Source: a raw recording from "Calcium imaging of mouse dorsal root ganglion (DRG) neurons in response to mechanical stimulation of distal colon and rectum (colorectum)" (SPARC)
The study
The authors remove the colorectum with its nerves and DRGs still attached, stimulate it mechanically and then chemically, and image ganglia from T12 to S1 to characterise colorectal sensory neurons and map where they lie.

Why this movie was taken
It is one of many recordings made across animals, ganglia and stimuli, not one chosen for what it shows. It films a live ex vivo L6 DRG from a female mouse, 16.7 weeks old, saline group. The stimulus, inferred from the file name, is probably graded colorectal distension (steps from 15 to 60 mmHg); onset times are not recorded. VGLUT2 sensory neurons express GCaMP6f, which brightens when calcium rises. Only a small share of a ganglion's neurons serve the colon. Top: widefield fluorescence, reduced in size. Bottom: the same field, aligned, showing each spot's rise over its baseline relative to its surroundings (black none, white 4%), lightly smoothed in space and time. This hides field-wide changes; focus shifts, movement or debris can also light it up, and rings or crescents are probably dust. 175 frames, 0 to 34.8 s, about 0.2 s apart (one in 12 of 2100 kept), so brief events can be missed. The record's frame rate does not fit this file; scale unknown.

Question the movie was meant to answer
Do any neurons in this ganglion change their calcium signal during the probable distension, and if so which, when and for how long?

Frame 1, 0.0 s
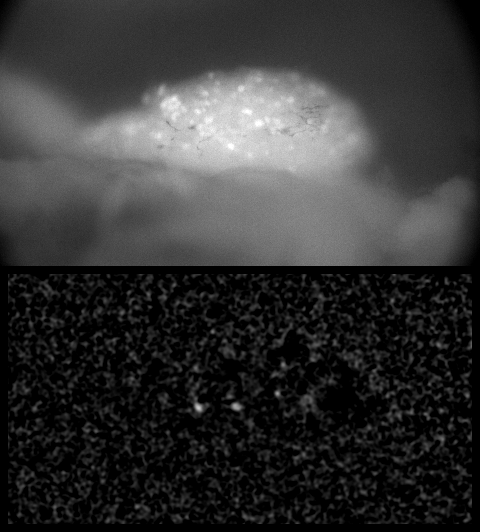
This L6 dorsal root ganglion holds the cell bodies of sensory neurons whose single axon splits, one branch running out to peripheral tissue and the other into the spinal cord. In the colorectum, known mechanosensitive endings depolarise when the wall stretches, and their spikes travel past the ganglion. Spikes that invade the soma open voltage-gated calcium channels, and calcium binding brightens GCaMP6f. The probable distension therefore tests which of these VGLUT2 neurons are wired to the colorectum and driven by stretch. Few should answer, since most L6 neurons serve other tissues.

Scattered somata, including a tight cluster near one shoulder of the ganglion, already stand out above a diffuse glow from deeper cells and fibres. That brightness alone does not mean firing, because it also reflects GCaMP level, depth and resting calcium. The dark branching lines are probably blood-filled capillaries or pigment cells.

Most of the ganglion sits near baseline, but two compact spots in its lower half, with fainter ones beyond, are already above it. They may be neurons with ongoing activity or calcium decaying from earlier firing. However, some lie near the dark branches, where a small shift could mimic a rise, so only their time course can decide.

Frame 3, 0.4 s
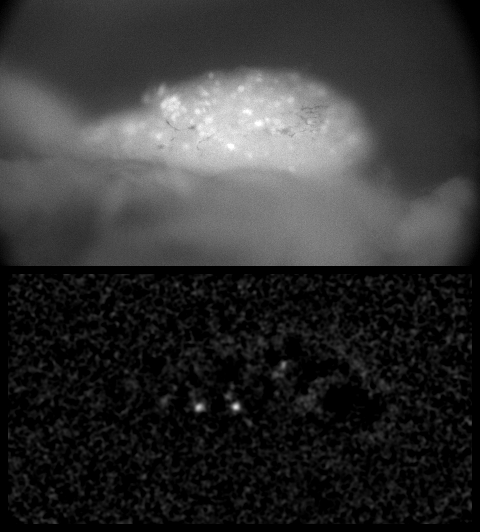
The two strongest candidate neurons stay above baseline for this first 0.4 s, at nearly equal strength (each about 4.5% above their surroundings), so these are sustained signals rather than single-frame flicker. The background noise falls at the same time, probably because the smoothing has few frames to average at the start, so the sharper look is not new firing. Persistence fits either ongoing spiking or calcium still being cleared by pumps and mitochondria. How fast that should be matters here: in a similar mouse preparation GCaMP6f resolved single spikes in DRG somata at up to 4 Hz (PMC6513768), so a single-spike transient can fall within a fraction of a second and only a sustained train should hold a soma bright.

A small spot in the middle of the ganglion fades quickly, roughly halving in 0.4 s, which is compatible with the tail of one or a few spikes. A fainter pair higher in the ganglion persists. The ganglion itself does not move, and no new neuron is clearly recruited, so there is still no sign of a response to distension.

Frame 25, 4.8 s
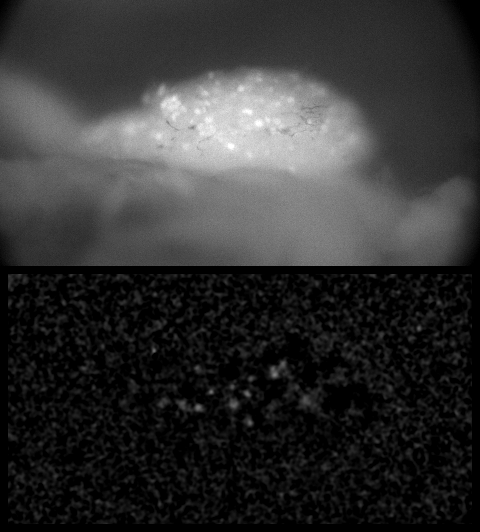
Several neurons now brighten and fade at different times while the ganglion lies still, which looks like independent, spontaneous firing before any shared stimulus. A compact soma just above one of the original pair flares to nearly 6% at about 1.0 to 1.2 s, falls by more than half within about a second, then flares again near 3.0 and 4.2 s. Repeated rises and falls in one place are what separate spikes or short bursts should do when pumps clear each calcium load before the next.

The higher pair builds from about 1.8 s, mainly in one member, which peaks near 6.5% at 3.4 to 3.6 s and has lost most of its signal by 4.8 s. A rise over a second or more suggests a longer train of spikes. The original pair meanwhile declines unevenly, so a steady tissue offset no longer explains it.

Tissue shift is a poor alternative here, since the whole ganglion stays in place to within a few hundredths of a soma diameter. Low-rate ongoing activity in sensory neurons, related to the gut or not, fits better. By 4.8 s no group of neurons has been recruited together.

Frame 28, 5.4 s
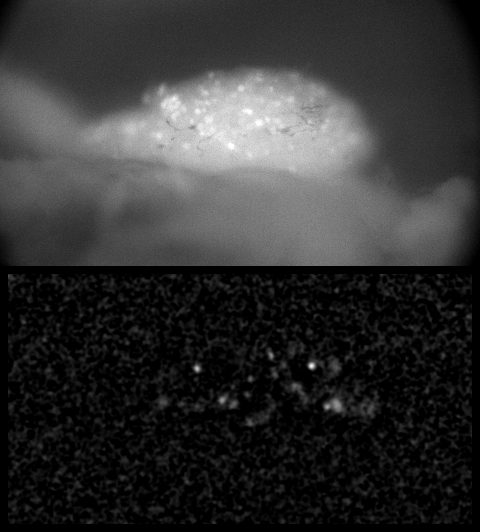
The ganglion shows its first coordinated response: within about 0.6 s several somata load with calcium just as the whole ganglion shifts slightly toward its crest. A distension step explains both, because inflating the colorectum pulls on the attached nerve and also stretches its mechanosensitive endings. The shift is centred on 5.0 s and is only about a twentieth of a soma diameter.

The soma nearest the bright cluster leads, rising by 5.0 s. The soma on the opposite flank follows at 5.0 to 5.2 s and reaches about 7% by 5.4 s, with the crest soma, a lower-flank soma and a central one climbing behind. These rises remain when the movement is removed, they are compact, and the brightest resting somata, whose edges would betray a displacement most, do not change. A volley of spikes entering these somata is therefore the better reading. GCaMP6f can rise this fast.

The broad flank patch brightens too. It is over twice as wide as the compact signals, so it may be one or more deeper, blurred neurons, or a focus effect. Firing should outlast the shift and fade only when the stretch is released.

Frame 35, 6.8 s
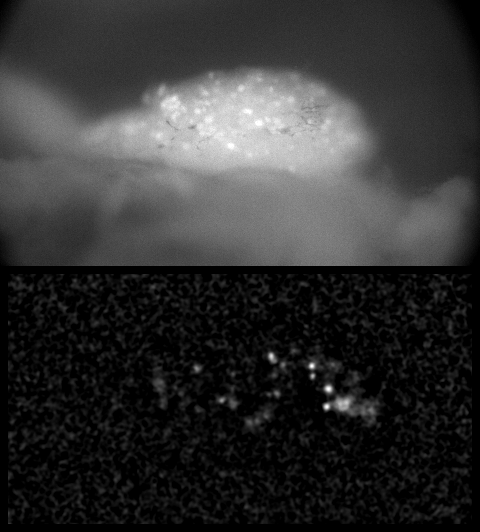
The stretch-driven neurons now develop in their own ways while the ganglion sits still in its shifted position, so their differences must come from the cells rather than from drift. The soma nearest the bright cluster peaks near 5.7% and eases to about 4% by 6.8 s, as an afferent that fires hardest at onset and then adapts would do. The opposite-flank soma peaks near 8% at about 5.8 s and eases only to about 6.5%, more like sustained firing.

Others are recruited later or load more slowly. The soma just below that flank cell, one lower on the same flank, and one beside the broad patch all climb to about 5 to 6% by 6.8 s, and the crest soma reaches about 6%. Different stretch thresholds, spike rates and depths could stagger them this way. A central soma peaks near 6.2 s and is already falling.

Most of the flank signals lie near the dark branches, but nothing moves there during their rise, and the broad patch has already levelled off while they keep growing. The original pair stays low, so the response involves a selected set of neurons, as expected when few serve the gut.

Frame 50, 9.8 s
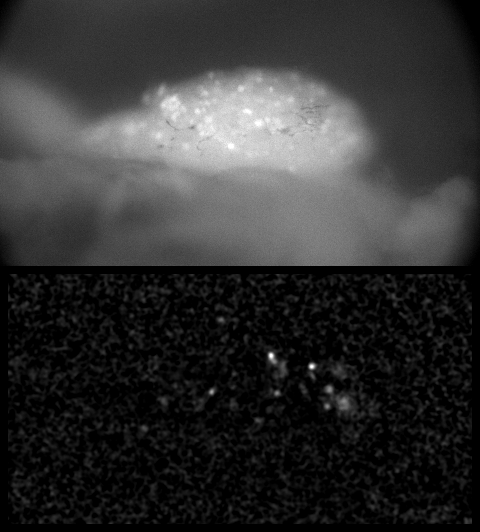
The ganglion keeps responding through a held distension, and its neurons separate into sustained and adapting types. The crest neuron climbs to nearly 8% by 8.4 to 9.2 s and the opposite-flank neuron to more than 9%. Holding such levels for seconds probably means continued spiking that balances calcium extrusion, as slowly adapting stretch afferents do.

The soma nearest the bright cluster instead declines to 2 or 3%, and the two neurons beside the broad patch fall from about 6% to 3 or 4%, one of them unevenly. The ganglion does not move during these declines, so they fit spike rates dropping under constant stretch. Gradual relaxation of the gut wall around the same volume or pressure could contribute.

From about 9.5 s the ganglion begins to slide back, roughly 4.5 s after the shift began. That matches the 5 s pressure steps used with this kind of preparation (PMC6513768). The crest and flank neurons are only starting to ease at 9.8 s, so their calcium lags the release, as a load awaiting clearance should. Onset and release thus bracket one probable distension step, which makes spontaneous firing a weaker explanation for the group.

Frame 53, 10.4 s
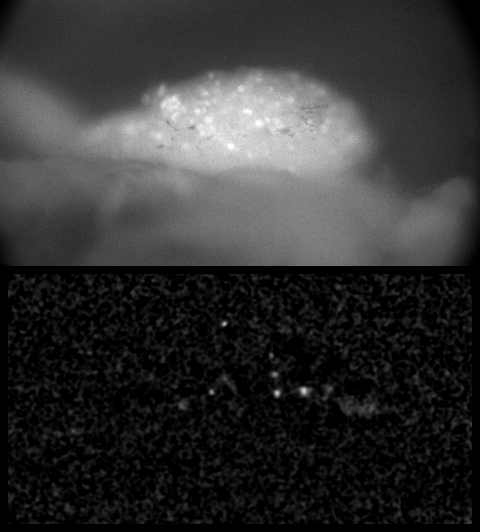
The stretch response ends: the ganglion has returned to its resting position, and the responding somata now lose their calcium together. The flank neuron falls from about 7.6% to 2.4% and the crest neuron from about 6.6% to 3.4%, with the lower-flank cells dropping alongside. They reach half their level roughly 0.5 to 0.7 s after the ganglion has slid halfway back, so the fade trails the release, as clearance does once spiking stops. A fall this quick suits GCaMP6f, which can separate single spikes in these somata.

Two other compact somata brighten as the stretch is lost, one in the middle of the ganglion and one at the edge of the dark branches, each near 5%. Their gain is not a handover between positions of the same cells, since they lie well away from the falling ones. The branch-edge soma was quiet when the ganglion last lay in this position, so position alone does not light it up. It may be firing on release or as fluid drains from the gut, and the mid-ganglion soma may be spontaneously active. A smeared signal at the far flank lies along the ganglion's margin and is more likely an effect of the movement.

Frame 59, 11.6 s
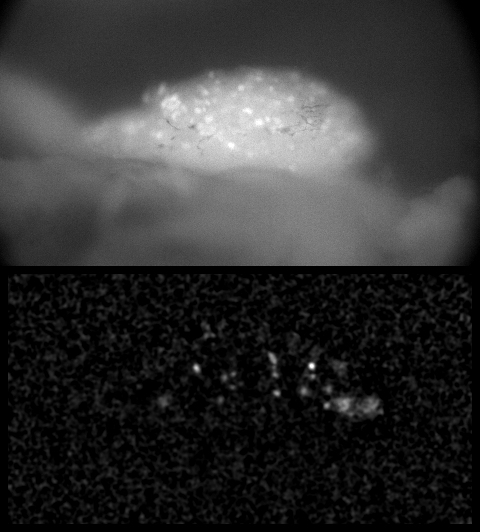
The ganglion rests for about a second and is then driven again, by what is probably a second and larger distension step. Until about 11.2 s the tissue is still, the earlier stretch responders are near baseline, and the mid-ganglion and branch-edge somata hold at about 5 to 6%, probably by continued firing.

At 11.3 s the ganglion shifts toward its crest again, about twice as far as before, yet still only a tenth of a soma diameter. Within 0.3 s many of the same somata light up: the one beside the bright cluster, the crest soma (its signal slightly elongated at first), the flank soma, which has reached about 7%, and the lower-flank and central ones. The same cells answering the same event points to afferents wired to the stretched gut. A displacement artefact should have roughly doubled with the shift, but the early rises are about the same size as before.

As these rise, the branch-edge and mid-ganglion somata begin to fall, so they behave in the opposite way. The far-flank patch also brightens, but it is diffuse and reaches the ganglion's margin, where movement matters more.

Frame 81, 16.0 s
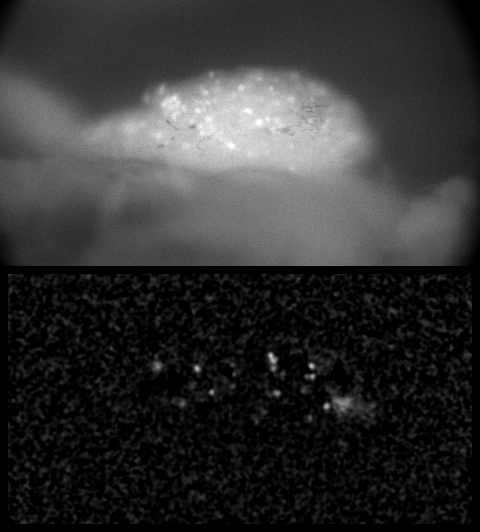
The stretch-driven neurons hold their calcium through a second step of nearly 5 s, the film's clearest shared plateau so far. The soma beside the bright cluster stays near 7 to 8%, the crest neuron near 8 to 9%, the flank neuron near 7 to 9%, and the soma bordering the broad patch near 6 to 7%. These are cells that answered the first step, the elongated high spot being the crest neuron again. The one beside the cluster responds about twice as strongly as before, which could reflect a higher pressure, while the flank and patch-border neurons respond about equally.

Continued spiking that balances calcium extrusion would produce this, as in slowly adapting stretch afferents. A central soma instead peaks near 12.4 s and drops to less than half, as a faster-adapting one would. By 16.0 s most have eased by a quarter or more while the ganglion is still displaced, so adaptation, not tissue sliding back, accounts for this early decline.

The mid-ganglion soma flickers in repeated brief rises throughout, unrelated to the held stretch, as spontaneous spiking would look. The spot split below the flank neuron and the dark hollow beside the patch leave some local focus change possible there.

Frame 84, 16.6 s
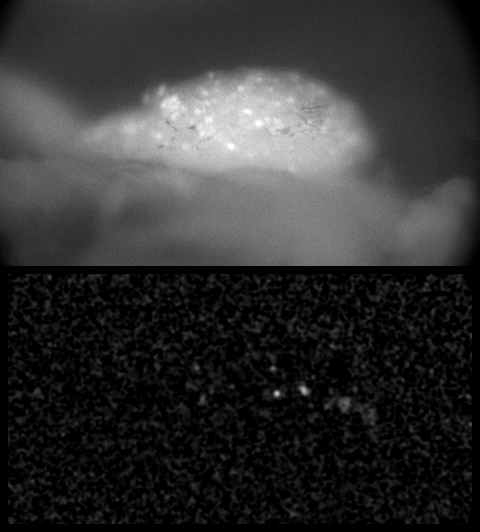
The second stretch response switches off as the ganglion slides back to its resting position at about 16.2 s, close to 5 s after it was displaced. That is the length of one pressure step in this type of experiment. The soma beside the bright cluster, the crest, flank and lower-flank neurons all fall together and are faint by 16.6 s, most having lost around half or more of what remained. The fall trails the movement by a few tenths of a second, as calcium clearance follows the last spikes.

Two somata gain as the others fall: the mid-ganglion one, already bright at 16.0 s, and the branch-edge one, which more than doubles to about 4%. These are the same two that brightened when the first step was released. A repeated, opposite response suggests that release itself, or fluid draining from the gut, could excite the branch-edge neuron. The mid-ganglion one flickers at other times too, so its timing may be chance. The shift could affect a cell so near a dark edge, but the branch-edge soma was quiet in this same position at the start of the film.

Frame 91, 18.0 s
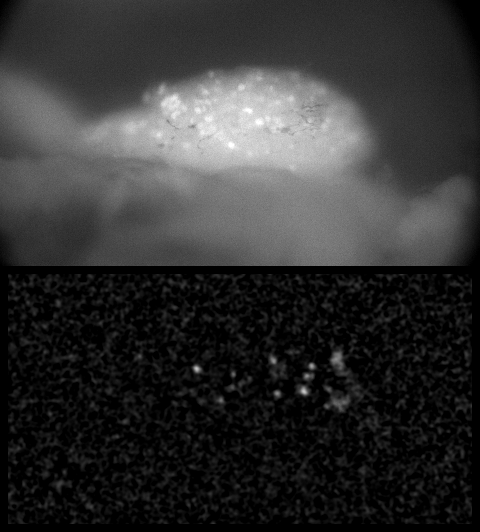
The ganglion goes quiet between steps, with one neuron still active, and then a third distension step probably begins. The mid-ganglion soma fades to about half by 17.6 s, while the branch-edge soma holds between 5 and 6% until 17.8 s. The tissue lies still over most of this time, so its steady level suggests continued firing in the gap between stretches, as it did in the previous gap.

At about 17.7 s the ganglion jumps toward its crest by roughly a sixth of a soma diameter, its largest shift so far. By 18.0 s the somata beside the bright cluster, on the crest, at the flank and just below it are all rising, and the branch-edge soma starts to fall. The same set has now answered three times, at about 5, 11.3 and 17.7 s. Shifts lasting nearly 5 s with gaps of about 1.5 to 2 s fit valve-controlled 5 s pressure steps (PMC6513768) much better than gut contraction, and their growing size fits rising pressure.

The diffuse patch along the upper flank appears slightly before the somata. Movement or focus may contribute there, but it does not explain the compact, recurring cells.

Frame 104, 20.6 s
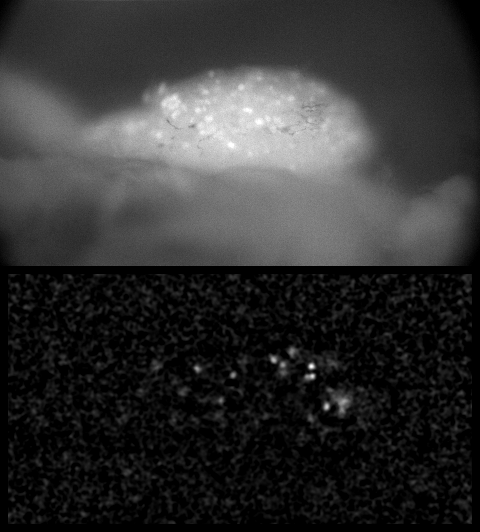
The soma beside the bright cluster gives a strong stretch response and then adapts. It reaches almost 9% by 18.8 s, stays near 8% to 19.6 s, and fades in place to about half by 20.6 s. The ganglion remains displaced and still all this time, so the fade is not release or movement. Spiking probably slows under constant stretch, and pumps then bring the calcium down.

Its neighbours follow other patterns under the same step. The flank neuron and the one below it, beside the mesh, keep climbing to about 6 or 7%. The crest neuron settles at 4 to 5%, lower than in the previous step. Beside the lower patch, one soma peaks at 19.6 s and then drops as the other rises, with no shift to exchange them, so two cells are probably firing at different times. Such variety is expected when afferents differ in threshold, adaptation and ending type.

The branch-edge soma loses more than a third of its signal in the first 0.4 s and keeps fading. As in the previous steps, it is active between stretches and suppressed or simply undriven during them. A 0.4 s fall is not too fast for GCaMP6f when spiking stops.

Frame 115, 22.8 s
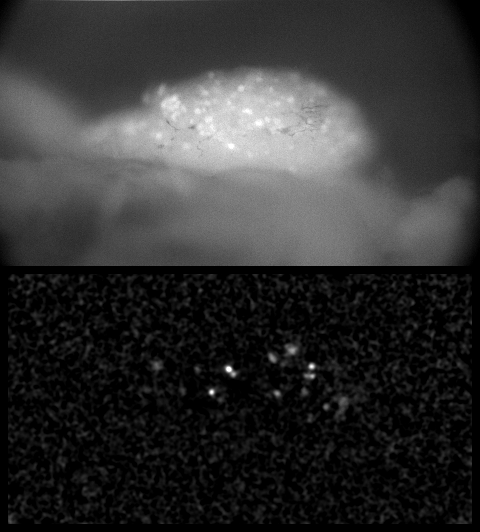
Two central neurons brighten near the end of the third step, each with its own time course, while the held stretch response carries on around them. The first emerges at about 21.0 s beside a soma that has responded to every step, and climbs from 2% to 8% by 22.8 s, as repeated spikes would if calcium entered faster than pumps cleared it. The second, nearer the bright cluster, rises from 2% at 22.0 s to nearly 6% by 22.4 s, more like a short burst. It has shown smaller brief rises both between and during steps, so this is probably spontaneous. The first had been quiet, so a high stretch threshold or late recruitment is possible for it.

The flank pair beside the mesh stays strong, with its upper member near 8%, until the ganglion slides back at about 22.6 s, again close to 5 s after being displaced. By 22.8 s the pair is easing and the soma beside the broad patch has fallen sharply. That marks the probable release of the step. The soma beside the bright cluster has already adapted to about 3%, whereas both central neurons remain bright through the movement.

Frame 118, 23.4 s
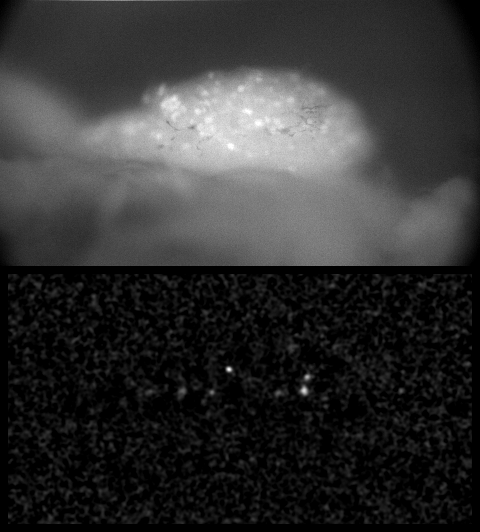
The third stretch response decays as the ganglion settles at rest, and the two central neurons decay with it at their own rates. The flank neuron falls from about 7% to 2%, the crest neuron from 4.6% to under 1%, and the soma beside the bright cluster, the one below the flank neuron and the faint one touching the first central neuron all fade too. Half is lost within about 0.5 s, as expected once stretch-driven spiking stops.

The first central neuron drops by about a third, from 8% to 5.5%, so it is either still firing at a lower rate or clearing a larger load. The second halves, a normal decay for GCaMP6f after a short burst.

The branch-edge soma, the lowest of the three at the mesh, again rises as the others fall, from about 3% to 5%. This is its third rise at a release, and the ganglion is nearly still while it grows. The sequence looks like sliding tissue because neighbours fade as it brightens, but the same soma has been active in each gap and fades in each step. A neuron excited by release or by outflow of fluid from the gut would behave this way.

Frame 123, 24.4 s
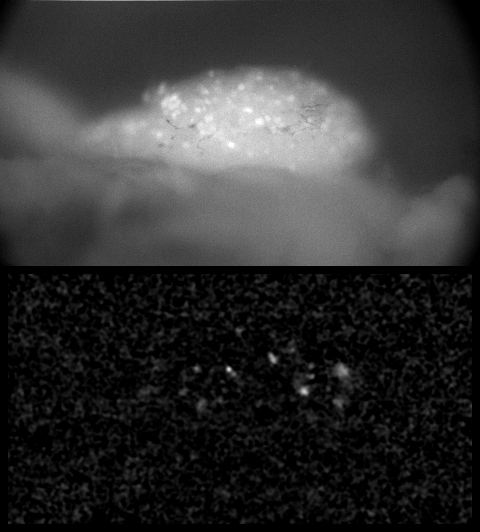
The ganglion enters a fourth step, about 6.4 s after the third began and at the same spacing as the others. Four 5 s pressures, usually 15, 30, 45 and 60 mmHg, are the standard series in this kind of experiment (PMC6513768), so this is probably the last and strongest. At about 24.1 s the ganglion jumps toward its crest by roughly a seventh of a soma diameter, close to the third shift. By 24.4 s the crest soma, the one beside the bright cluster and the one below the flank neuron have climbed to about 4%, and a broad patch fills in along the flank.

Before this, in the gap, the first central neuron had faded from 5.5% to 2.4% by 24.0 s, and it now recovers with the step to 4.5%. Its new "tail" is the adjoining soma that has followed every step, rising again, so two neighbouring cells are probably active rather than one being smeared.

The branch-edge soma held near 6% through the gap and starts to fall once the stretch begins. Low in the ganglion, below the bright cluster, the neuron seen at the start of the film begins to brighten again after a long silence.

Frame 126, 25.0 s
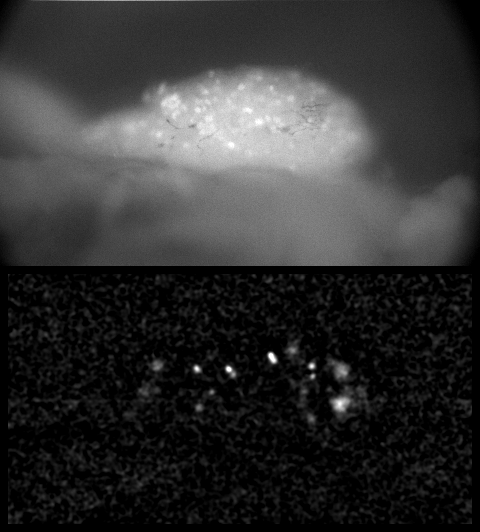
The fourth stretch response builds quickly to full strength, and the recurring afferents lead it. The soma beside the bright cluster reaches 6 to 7% by 24.6 to 25.0 s, its fourth such rise. The crest neuron doubles from 4% to 9%, stronger than in any earlier step. The flank neuron passes 6%, and the first central neuron, silent during the first two steps, reaches 7.5%. A neuron joining only in the later steps might have a high stretch threshold, but it rose late in the third step and lingered after it, so one film cannot settle that.

Not every cell answers again. The two lower-flank neurons that responded in all three earlier steps stay near or below 2%, even though the shift is one of the largest. A displacement artefact would not vanish under a larger shift, so fatigue, adaptation or a change in firing is more likely. The crest signal is elongated, which may be two touching somata, since its lower end has varied separately.

The branch-edge soma loses half its signal between 24.4 and 25.0 s, its usual fall once a step begins. The broad flank patch strengthens with the step and could be deeper, blurred neurons.

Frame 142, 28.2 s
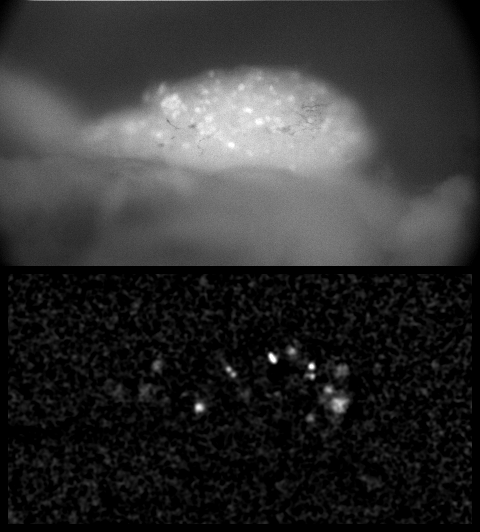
The stretch-driven neurons hold or adapt through the fourth step while the ganglion stays still in its shifted position. The crest neuron remains at 8.5 to nearly 10% and the flank neuron near 8%, which fits slowly adapting afferents that keep firing as long as the wall is stretched. The soma beside the bright cluster fades in place from nearly 7% to about 3% by 26.0 s and to almost nothing by 28.2 s. It has also declined within earlier held steps, and here it does so sooner, as an adapting or tiring afferent might.

The soma below the cluster climbs gradually from 3% at 25.0 s to nearly 6% at 27.2 s and holds. It stayed dark through the previous two steps, so late recruitment, spontaneous firing or sensitisation are all possible. No movement accompanies its climb.

The two touching central neurons trade places: the first peaks near 9.5% at 25.6 s and falls, while its neighbour peaks near 6.6% at 27.2 s and then eases. With the tissue still, that is better read as two somata firing at different times than as one signal creeping. Beside the flank patch, one soma gives a brief rise near 28 s.

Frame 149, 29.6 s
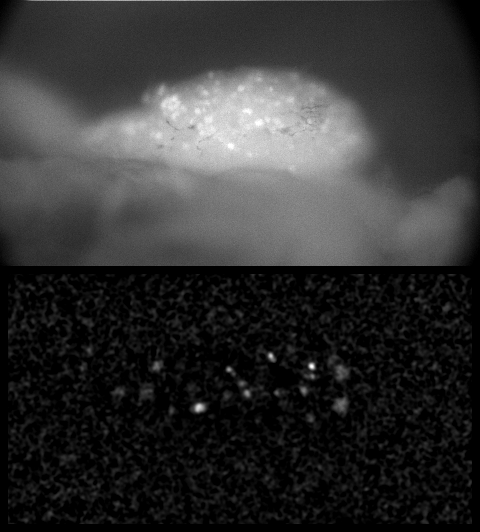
The fourth step ends: the ganglion slides back at about 29.2 s, some 5 s after it was displaced, and the stretch-driven neurons begin to lose calcium. The crest neuron stays near 9% to 29.2 s and is at 6% by 29.6 s. The flank neuron eases from more than 9% to about 7%, the cell below it from 5.7% to 3.7%, and the broad flank patch weakens more slowly. Their fall again lags the movement by several tenths of a second, as extrusion of a calcium load would. The tissue is returning to its resting position rather than taking a new one.

A chain of small spots appears through the centre from about 29.2 s, and the mid-ganglion soma flares again. The first central neuron rises from 2% to 4%. These come at release, so some may be afferents excited by unloading or by fluid draining, while others belong to cells that have flickered throughout. A slanting chain at the moment of movement may also be partly a shift of a bright fibre or vessel edge.

The soma below the cluster holds at about 5% through the release, so its firing or calcium load no longer follows the stretch, if it ever did.

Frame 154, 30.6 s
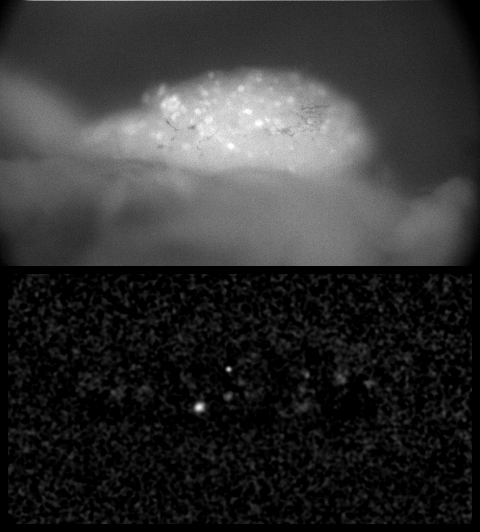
The last stretch response finishes clearing, leaving the soma below the bright cluster as the main sustained neuron. By 30.6 s the crest neuron has dropped from 6% to about 1% and the flank neuron from 7% to 2.5%, with the cell below it and the broad patch fading alongside. The ganglion is back at rest from about 30.0 s, so the remaining decay happens mostly in still tissue and is clearance rather than movement. These larger loads take about a second to leave, a little longer than after earlier steps.

The soma below the cluster stays at about 5.3% and looks compact and round. It began to climb with the fourth step but has not fallen with it, so it is either firing on after the stretch, as some sensitised afferents do, or active for unrelated reasons. Displacement cannot explain it: the ganglion lay in this same position in the three earlier gaps, and in the later two this soma was dark.

The central chain breaks up, leaving the first central neuron at about 5%. It is compact and was active before the release, so it is probably still spiking. The branch-edge soma rises only weakly after this release, unlike after the first three.

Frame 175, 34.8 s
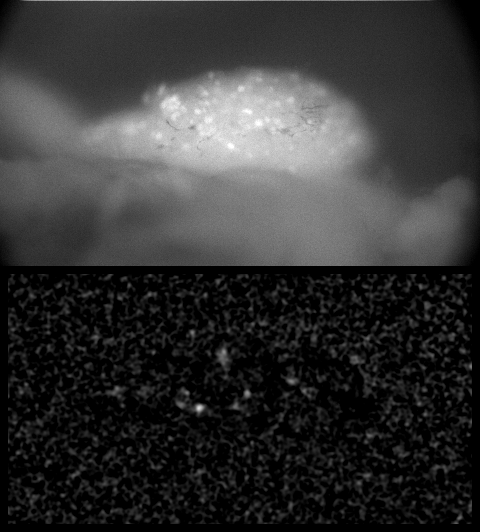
The ganglion ends the film at rest, with its stretch-driven neurons silent and a few others still active. The crest, flank and lower-flank neurons and the soma beside the bright cluster stay near baseline, and no fifth shift comes. That is what a series of four distension steps should leave behind, and it shows that the grouped responses stop when stretching stops.

The soma below the cluster remains at 4 to 5% in place. It has been above 4% for about 9 s, since the fourth step, so sustained spiking is likely, although without a decay it is not proven. A broken arc of weaker spots develops beside it, strongest near 32 s and lying roughly along a dark curved branch. A vessel edge or focus change may contribute to that arc, and part of it flickers as a firing cell might.

The first central neuron dips at about 31.6 to 32 s, returns to nearly 5% at 32.8 s and is almost gone by the end, and the mid-ganglion soma flares near 31.6 and 33 s. Both look like intermittent spontaneous firing. A broader signal high in the ganglion builds from 31 s to about 3% and persists, probably a deeper neuron, though defocus would look similar.

